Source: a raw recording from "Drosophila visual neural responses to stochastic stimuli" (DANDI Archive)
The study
The authors altered ion channel expression in single cell types of the fly's motion-detection circuit and asked how the timing of excitatory and inhibitory signals relates to the speed tuning of motion detection. The direction-selective cells are T4 (light edges) and T5 (dark edges); CT1 is an inhibitory amacrine cell in this circuit.

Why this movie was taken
It is one of many recordings of visual responses, not chosen for what it shows, and may be uneventful. This female Drosophila melanogaster is a control with no manipulation listed; other flies in the set carry RNAi against the calcium channel cacophony in CT1. Lobula terminals of CT1 express GCaMP6f (brighter when calcium rises), imaged in the living fly by two-photon microscopy (930 nm). One grayscale fluorescence panel. Visual stimuli were used in the session, but what was shown during this clip is not stored. The clip is an excerpt (raw frames 7241-8020 of 11577), 4 raw frames averaged per movie frame, 195 frames over 0-59.69 s at the stated 13 Hz (the series header says 3 Hz, taken as an error). Frames appear already motion-corrected; 1 px smoothing, fixed contrast, no bleaching correction. Stripes or uniform flicker are probably stray stimulus light. Scale not recorded; orientation may be rotated or mirrored.

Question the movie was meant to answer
Does calcium in the CT1 lobula terminals change over time during a session with visual stimuli, and if so where and how fast?

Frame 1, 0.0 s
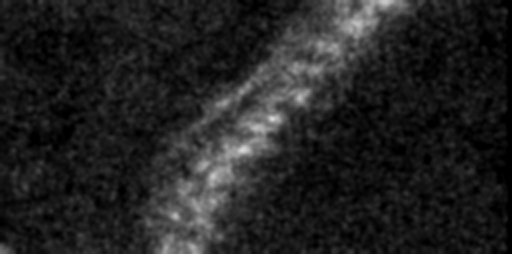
CT1 is an inhibitory amacrine neuron, and other work shows that one such cell spans each optic lobe, sending a terminal into nearly every visual column of the medulla and of the lobula's outer layer. In the lobula those terminals receive columnar input, notably from Tm9, and release GABA onto T5 dendrites. This helps T5 respond to dark edges moving one way and not the other. Thin connecting neurites let neighbouring terminals act largely as separate compartments, so calcium can rise in one column without spreading through the whole cell. Voltage-gated channels such as cacophony probably help couple depolarization to this calcium; this control fly shows the system without that knockdown.

Here the CT1 lobula terminals form a curved band of clustered bright puncta, consistent with a layer of column-by-column endings, while the surrounding neuropil stays nearly dark because it lacks GCaMP6f. A thinner strand along one edge may be neurites or another part of the arbor. All along the layer the terminals give moderate, uneven signal. A single frame cannot separate resting calcium from differences in indicator level, terminal volume or photon noise, so this is only a reference. Columns following a moving stimulus should brighten in sequence, whereas a full-field change should lift them together.

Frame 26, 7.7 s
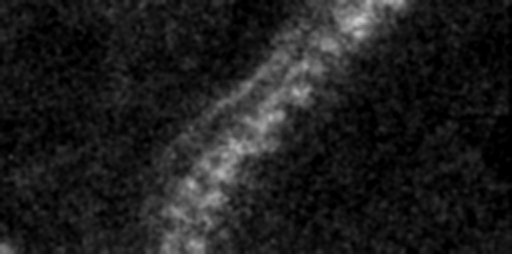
The CT1 terminals raise and lower calcium together in this interval. Signal along the whole layer climbs by about 40% between 1.5 and 4.3 s, dips by 4.9 s, then climbs again by more than a third to a peak at 6.5 s. It has lost almost 30% of that peak by 7.7 s. GCaMP6f can follow changes over one to two seconds, so shared columnar input growing and fading, as a full-field luminance change might cause, is the simplest reading. In other work, CT1 lobula terminals respond positively to a dark bar in their own column and lose signal to a bright one (PMC8371135), so a rise could mean local darkening, but the stimulus is unknown.

The gain is similar in every part of the layer, from the brighter end to the opposite end, and the endings keep their relative pattern. The unlabelled neuropil shows no matching rise, which argues against stray stimulus light. Individual endings do change outline from moment to moment, through noise and probably small movements, but these local changes are much smaller than the shared one. No brightening passes from column to column in order.

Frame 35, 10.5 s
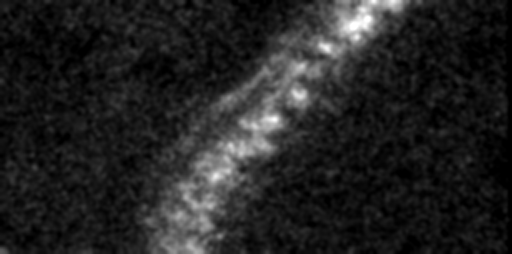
The CT1 terminals first lose calcium and then take it up abruptly together. Signal falls by roughly a further fifth to a low at 9.5 to 9.8 s, about 40% below the 6.5 s peak, then rises by about 60% within 0.7 s. The rise reaches the whole layer. It is largest at the brighter end, at nearly 80%, but still about half at the opposite end, so it is shared rather than confined to a few columns. A slow loss followed by a fast gain fits columnar input that fades and then returns in many columns at once, opening voltage-gated channels in the terminals.

The unlabelled neuropil does not brighten, which argues against stray stimulus light. The thin strand gains some light, probably because glow from the terminals beside it spills onto it, but its contrast against its immediate surroundings hardly changes. A general gain in collected light should have raised that contrast too. No column-by-column order is resolved, so a shared luminance change or an edge crossing all these columns within a fraction of a second could both explain the rise.

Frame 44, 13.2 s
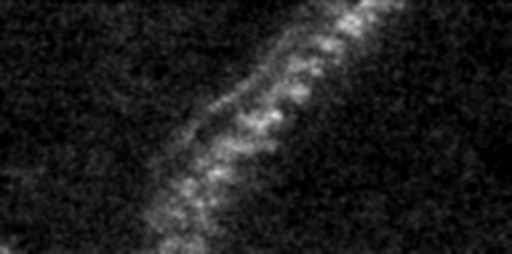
The CT1 terminals hold their raised calcium for about two seconds, then lose much of it quickly. Signal peaks at 11.1 s and sags by 11.7 s, but is back near its peak at 12.0 s and remains high until about 12.6 s. It then drops by more than a fifth by 13.2 s, bringing the total loss since the peak to about a third. The loss is seen in every part of the layer and is somewhat larger at the brighter end.

At 13.2 s the thin strand is at least as crisp as before while the terminals are dim, so a general loss of light is a poor explanation. A plateau this long outlasts what GCaMP6f would show after one brief calcium pulse, so input probably continued through it. The final drop within about 0.6 s is close to indicator speed and fits that input ending while pumps clear calcium. Columns fade together without a resolved sequence, which favours shared input but cannot identify the stimulus.

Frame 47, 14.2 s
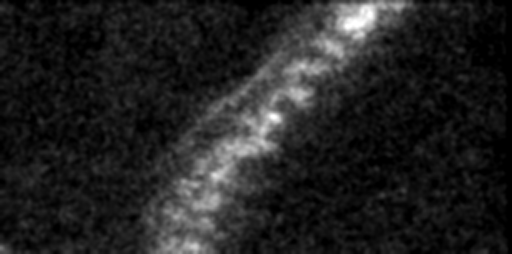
The CT1 terminals begin another clear calcium rise here. They remain dim at 13.5 s, recover slightly by 13.8 s, and gain about a third by 14.2 s, nearly all of it within 0.3 s. Every part of the layer joins in: the brighter end gains half and the opposite end about a quarter. The strand's own contrast barely changes, so the added signal belongs to the terminals.

Three shared rises have now begun, near 5, 10 and 14 s. That could reflect a repeating stimulus driving columnar input such as Tm9, but three events with uneven gaps and different durations cannot establish a rhythm. One compact ending midway along the band stands out at 14.2 s, and a blank margin shows that the frame was shifted sideways to correct movement, so that single ending's brightness is less certain than the layer-wide gain. No column-to-column sequence is resolved.

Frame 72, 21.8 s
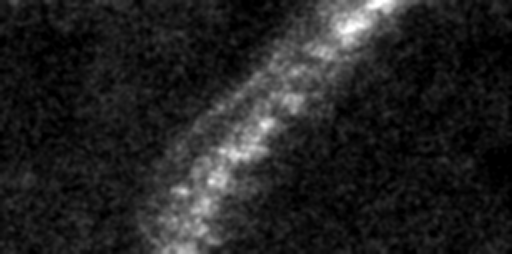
The CT1 terminals keep most of the calcium gained at 14.2 s for more than seven seconds. Signal along the layer eases by about a tenth at 14.8 s, dips once to about 20% below the 14.2 s level at 16.0 s, and otherwise fluctuates by about a tenth up to 21.8 s, far above the lows at 9.8 and 13.5 s. GCaMP6f would have decayed within a second or so after one brief event, so columnar input to many terminals probably stays high or is renewed repeatedly through this period. Slow calcium clearance alone would give a steady decline, which is not seen.

The small fluctuations are also shared along the layer, so they are not just noise in separate endings. No regular 4 s rhythm shows in this plateau. Endings midway along the band change outline, and noise or small movements probably explain most of that local variation. The brighter end shows a larger fractional gain than the rest, which could reflect stronger input there or a difference in indicator or depth.

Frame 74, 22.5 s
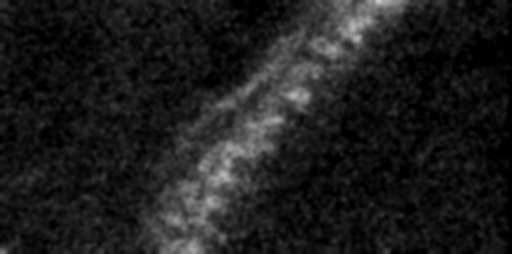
The CT1 terminals lose calcium together, ending the long plateau. Signal falls by about a quarter between 21.8 and 22.5 s, most at the brighter end but by about a fifth or more elsewhere along the layer. That is fast enough to be near the limit of GCaMP6f decay, so input to many columns probably stopped or reversed at nearly the same time while pumps cleared calcium. In other work a bright bar lowers signal in the CT1 terminal it falls on (PMC8371135), so active suppression is as possible as a simple loss of excitation.

The thin strand stays visible and the gap between it and the terminals looks darker, as expected if the terminals dim while the strand does not. Some endings change outline, so a small shift of the imaging plane may add local differences, such as one mid-band ending that stays bright, but it does not readily explain a loss shared by the whole layer. No order among the columns is resolved.

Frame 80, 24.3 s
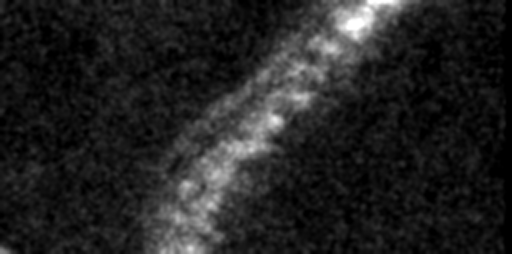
The CT1 terminals stay low in calcium for almost two seconds and then take it up abruptly together. Through 24.0 s the layer remains about a fifth below its earlier plateau, with only small fluctuations. Within the next 0.3 s it brightens by about 30%, and every part gains, from about 40% at the brighter end to about 25% farther down. A start this abrupt fits synchronized columnar input opening calcium channels in many terminals at once, and it resembles the rises at 10.5 and 14.2 s.

Movement is a weaker rival. The blank margin is widest at 24.3 s, but a nearly equal sideways correction is already present while the terminals are dim, and the strand's own contrast is almost unchanged. The endings also keep their relative pattern, whereas a new depth should bring different endings into view. All the gain falls within one step, so no column-by-column sequence is resolved.

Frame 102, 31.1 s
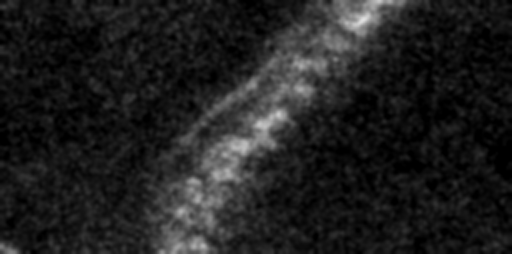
The CT1 terminals hold raised calcium for most of this interval and lose it near the end. Signal stays high until 25.5 s, dips by about 15% at 26.2 to 26.5 s, then rises to the highest level so far at 27.4 s, about a third above the dip. It eases through 29.2 s, peaks again at 29.8 s, and has lost about a quarter by 31.1 s. Each change appears along the whole layer. Renewed columnar input shared by many terminals would produce this sequence, because a single calcium pulse would not rise again.

The last drop is largest at the brighter end and smallest farther down, so columns may differ in how strongly they are driven. The strand keeps its contrast whether the terminals are bright at 27.4 and 29.8 s or dim at 31.1 s, so neither a general change in collected light nor simple refocusing explains the pattern. Individual endings still change outline slightly. No sweep across columns is resolved, and the two peaks about 2.4 s apart are too few to show a rhythm.

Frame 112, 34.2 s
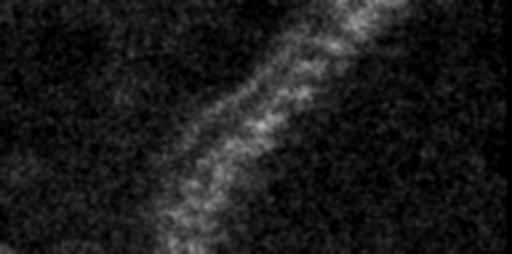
The CT1 terminals drain slowly to the lowest calcium signal so far. After a brief partial recovery at 31.4 s, signal along the layer falls by about a third over almost three seconds, most steeply from about 32.6 s, and by 34.2 s it is only about half of the 29.8 s peak. The decline affects every part of the layer and is largest at the brighter end, while the mid-band pair remains the most visible. A loss this gradual is slower than GCaMP6f decay alone, so columnar input is probably weakening over seconds rather than stopping at once. It is too quick for bleaching to be the main cause.

The endings look noisier as they dim, but together they keep the same relative pattern, and the strand's contrast stays close to its earlier value. A shift to another depth would be expected to change both. The endings fade without a resolved order, so no travelling signal is evident. A slowly changing luminance shared by these columns, or a change in the fly's own state that acts on the whole pathway, could cause such a fall.

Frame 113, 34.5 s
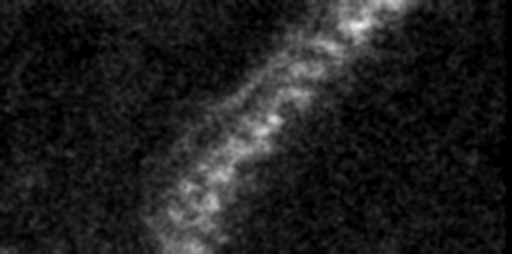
The CT1 terminals take up calcium again, gaining more than 40% within about 0.3 s and so ending the slow decline. The brighter end gains most, at nearly 60%, but the mid-band endings, those between them and those farthest down all rise by about 35 to 45%. Such a fast gain in every sampled column fits a shared input depolarizing many terminals at once. No order among columns can be resolved from a single step.

The strand's total light rises only slightly and its lower part looks fainter, so a general increase in collected light is unlikely. Endings sharpen somewhat, as brighter endings will against the same noise. A depth shift could alter individual endings, but it would not be expected to lift the whole layer so evenly. One step cannot show how long the rise will last.

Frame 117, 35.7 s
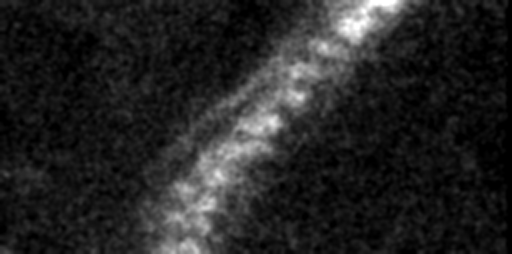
The CT1 terminals build calcium further, gaining about another third in a little over a second. Signal is level at 34.8 s, then climbs at each step through 35.1, 35.4 and 35.7 s until it is nearly double the 34.2 s trough. All parts of the layer gain about 30%, and the brighter end about half. A fast first step followed by a graded climb fits columnar input that switches on in many columns together and then continues, so that calcium accumulates in the terminals. It shows no resolved sweep along the layer.

At 35.4 s several endings and the strand closely resemble their 34.5 s shapes, yet the layer is clearly brighter, so a shift in depth explains this poorly. The steady level at 34.8 s also shows that the earlier jump was a real change rather than a one-moment flicker. The larger gain at the brighter end could reflect stronger input or a lower resting signal there.

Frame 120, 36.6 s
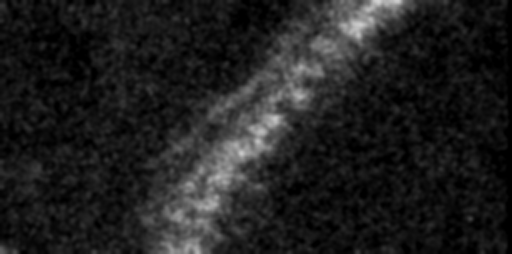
The CT1 terminals lose part of the calcium they had built up, mostly within about 0.6 s. Signal stays at its peak through 36.0 s, then falls by about a quarter by 36.6 s. The brighter end loses most, about 37%, and the rest of the layer roughly 20 to 30%. After a climb of more than a second, this quick fall fits columnar input weakening or ending, with pumps clearing calcium at close to the speed GCaMP6f can report. Together the rise and fall make a clear shared transient peaking near 36 s.

The strand stays visible and is slightly more distinct at 36.3 s, so a general loss of collected light is unlikely. One mid-band ending remains compact while the brighter end is already falling, but the mid-band endings as a group begin to fall in the same step, so this is no evidence of a travelling signal. The layer at 36.6 s is still well above the 34.2 s trough, so calcium has not fully cleared.

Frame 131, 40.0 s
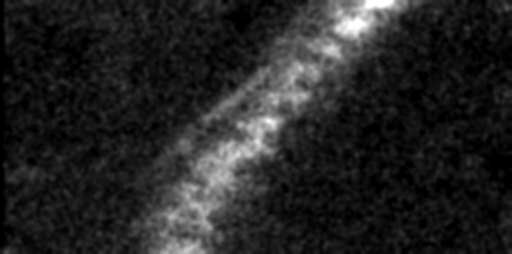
The CT1 terminals recover their calcium signal within about a second and hold it to the end of this interval. Signal gains about a quarter by 37.5 s, eases by about a tenth between 38.2 and 39.1 s, then climbs to a second high at 40.0 s, near the 36 s peak. Every part of the layer follows this course. Gains are larger at the brighter end, but the endings farthest down also rise by about a quarter. So the 36.6 s low was a brief interruption, and shared columnar input probably resumed and continued.

A plateau of about three seconds outlasts GCaMP6f decay from one event, which favours sustained or repeated input over a single pulse. Individual endings change between diffuse and compact and the blank margin switches sides by 40.0 s, so some movement continues. The strand's own contrast does not rise along with the terminals, which makes a general gain in light unlikely. Neighbouring parts of the layer rise in the same steps, so no sweep is resolved.

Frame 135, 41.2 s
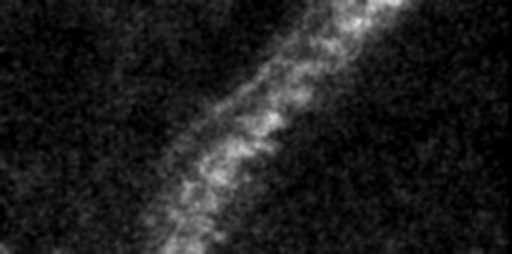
The CT1 terminals lose calcium over about a second, so the 40.0 s high was brief. Signal along the layer falls at every step, about a tenth in the first 0.3 s and about a fifth in all by 41.2 s. The brighter end loses most, about a quarter, and the endings farthest down about a sixth. The mid-band endings pause at 40.6 s, when one still stands out as a compact point, before falling with the rest. A fall at this pace fits shared columnar input weakening and calcium being cleared. The small lag is too close to the moment-to-moment flicker to show a travelling signal or different clearance between compartments.

The strand stays visible and becomes more distinct while a darker gap separates it from the terminals, as expected if only the terminals dim. That argues against a general loss of light. Endings change outline slightly, so depth shift may add to local differences, but the shared fall is better explained by calcium.

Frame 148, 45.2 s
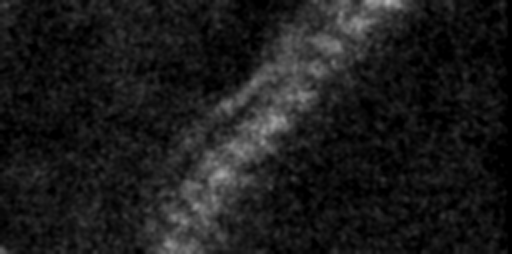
The CT1 terminals fall sharply, rebound, and then drain slowly to a deep calcium trough. Signal drops a further 15% by 41.5 s, jumps by about 40% to a brief peak at 42.2 s, and loses about 15% again in the next 0.3 s. The jump and loss are shared along the layer, and they are near the speed GCaMP6f can report, so a short pulse of shared columnar input is a good explanation. From 42.5 s the layer then declines for almost three seconds, losing about a third by 45.2 s and ending close to the 34.2 s trough. As with that trough, a fall this slow fits input weakening gradually rather than GCaMP6f simply decaying after one event.

The decline includes every part of the layer and is largest at the brighter end. The strand stays distinct against its surroundings throughout, so bleaching or a general loss of light is unlikely to be the main cause. The endings look blurred by 45.2 s, partly because dim endings stand out less from noise, so a small depth shift may exaggerate the last step. Columns fade without a resolved order.

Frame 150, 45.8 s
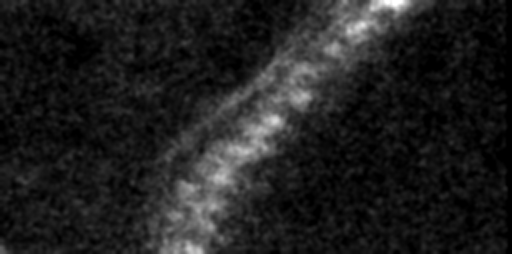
The CT1 terminals take up calcium together at 45.8 s, ending the slow decline. At 45.5 s they are still at the trough, then within 0.3 s the layer gains about half. Every part joins in, with gains of about 60% at the brighter end, about 40 to 50% through the middle and lower endings, and about 50% farthest down. A gain this abrupt across so many columns fits a shared input, perhaps a luminance change relayed by cells such as Tm9, that opens calcium channels in many compartments at once. It occurs within one step, so no order among columns can be resolved. A slow loss ended by an abrupt rise repeats the pattern seen at 9.8 to 10.5 s and at 34.2 s.

The endings look more compact after the rise and the strand becomes a thinner line, so some refocusing may contribute. But the strand gains much less light than the terminals and no contrast, so most of the added signal is in the terminals.

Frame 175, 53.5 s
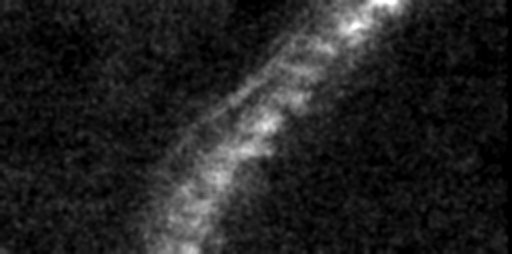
The CT1 terminals hold the calcium signal gained at 45.8 s for several seconds, then dip and recover. The layer gains a further fifth by 46.2 s, stays close to that level with small shared fluctuations through 49.2 s, and eases by about a fifth to 50.8 s. After a small recovery it drops by about a quarter between 51.7 and 52.3 s, then climbs back to the earlier plateau by 53.2 s. At 53.5 s the brighter end, the mid-band and the endings farthest down are well recovered, those between the first two slightly less.

GCaMP6f would have decayed after one brief calcium pulse, so sustained or repeated columnar input explains this plateau better. The small fluctuations riding on it favour input that keeps varying over slow clearance alone. The strand alternates between diffuse and crisp from 47.1 to 51.1 s without the layer dimming to match, and it persists during the 52.3 s low, which argues against focus or a general loss of light as the main cause. No sweep across columns is resolved.

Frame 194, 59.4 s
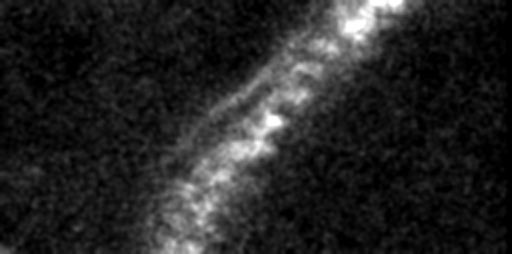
The CT1 terminals go through a calcium trough and then rise to their highest level of the clip. The layer gains by 54.5 s, fades through 55.4 s, and falls to a shallow trough at 56.6 to 57.2 s, about a quarter below 54.5 s. It then gains about a fifth in one step at 57.5 s, eases slightly at 58.5 s, and climbs to its maximum at 59.4 s, about twice the deepest troughs at 34.2 and 45.5 s. Shared columnar input that fluctuates over a second or two would produce this. The brighter end gains most in the last climb and the endings farthest down least, so columns may differ in strength of drive.

At 59.4 s the strand is crisp while the terminals are bright, and crisp strands have also accompanied dim terminals, so focus does not set terminal brightness. Better focus could still sharpen the one mid-band ending that stands out. Such strong signal this late means bleaching has not reduced the indicator much. No sweep is resolved, and without the stimulus record visual drive remains unproven.

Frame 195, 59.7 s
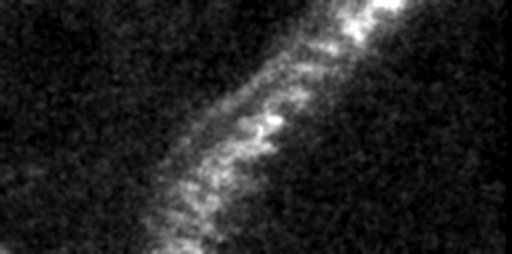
The CT1 terminals largely keep the calcium signal they had at 59.4 s, losing only about 6% along the layer in this last 0.3 s. The mid-band ending and the brighter end remain the strongest points. The mid-band ending shrinks to a smaller compact spot, with a narrow bright link below it, and endings farther down the layer look more diffuse. Such local reshaping is too fast for growth and probably reflects noise or a small depth shift, since the strand also broadens and softens. One further moment cannot show how long the high signal lasts.

Across the clip, CT1 calcium rises and falls about twofold, over 0.3 to several seconds, and nearly all of the change is shared by every part of the layer at the same time. Movement alters single endings but does not explain this common signal. Slow declines often end in abrupt rises. Neither a reliable rhythm, a travelling sequence nor a link to a stimulus is established.

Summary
CT1 is an inhibitory amacrine cell. In other work, its lobula terminals, one per column, receive input from Tm9 and Tm1 (PMC6338461), act as nearly separate compartments and inhibit T5 dendrites, helping T5 detect the direction of moving dark edges. Here GCaMP6f reports calcium in a layer of clustered terminals. Their arrangement stays stable while their signal rises and falls together, about twofold between the deepest troughs and the final peak. A rise peaks at 6.5 s and fades to a trough at 9.5–9.8 s. An abrupt rise at 10.5 s lasts about two seconds. After a low at 13.5 s, signal jumps at 14.2 s and stays high to 21.8 s, then is low from 22.5 to 24.0 s. It is high again from 24.3 to 29.8 s, drains to a trough at 34.2 s, and recovers to a peak near 36 s. A dip at 41.5 s and a brief peak at 42.2 s precede a slow decline to 45.5 s. An abrupt rise at 45.8 s begins another plateau, broken by lows at 52.3 and 56.6 s, and the clip ends near its maximum.

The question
Yes: terminal signal changes clearly over time, and calcium is the best explanation. The changes occur along the whole layer at once, and a single shared time course accounts for over 90% of the variation between its parts. Fractional swings are somewhat larger at the brighter end. The fastest rises add about 30–50% in 0.3 s, at 14.2, 24.3, 34.5 and 45.8 s. Falls range from about a quarter in 0.6 s to about half over four seconds. Between troughs and peaks the endings keep their relative pattern, the unlabelled neuropil does not follow them, and the neighbouring strand keeps its own contrast, so stray light, bleaching and focus are poor explanations, although small movements alter single endings. Without a static second fluorophore, absolute amplitudes remain uncertain. No sweep along the layer is resolved at 0.3 s sampling. No rhythm stands out: a regular 4 s cycle of moderate size would probably have been seen, a slower one might not. The stimulus is unknown.

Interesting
Nearly all columns change in unison, although CT1 terminals can work separately. Common input is the likeliest cause, such as full-field luminance: CT1 terminals respond positively to a dark bar in their own column and lose signal to a bright one (PMC8371135). A change in the fly's state or a signal spreading through the cell could also do it. I am confident of the synchrony but not of its cause. Local bars, full-field flashes and darkness in the same fly, with walking recorded, would separate these.

Calcium tends to drain slowly and return abruptly: declines of two to four seconds end in rises of 0.3–0.7 s near 10, 34 and 46 s. Input that fades through adaptation and then returns suddenly could explain this. Confidence is moderate for the shape and low for the cause. Luminance steps of different durations, with Tm9 imaged in parallel and then silenced, would test it.

The thin strand hardly changes its own contrast while the terminals lose about a third between peaks and troughs. If it belongs to CT1, calcium entry may be concentrated in the terminals. Confidence is low, because its identity is unknown. Volumetric imaging with a structural label, then tracing, would settle this.

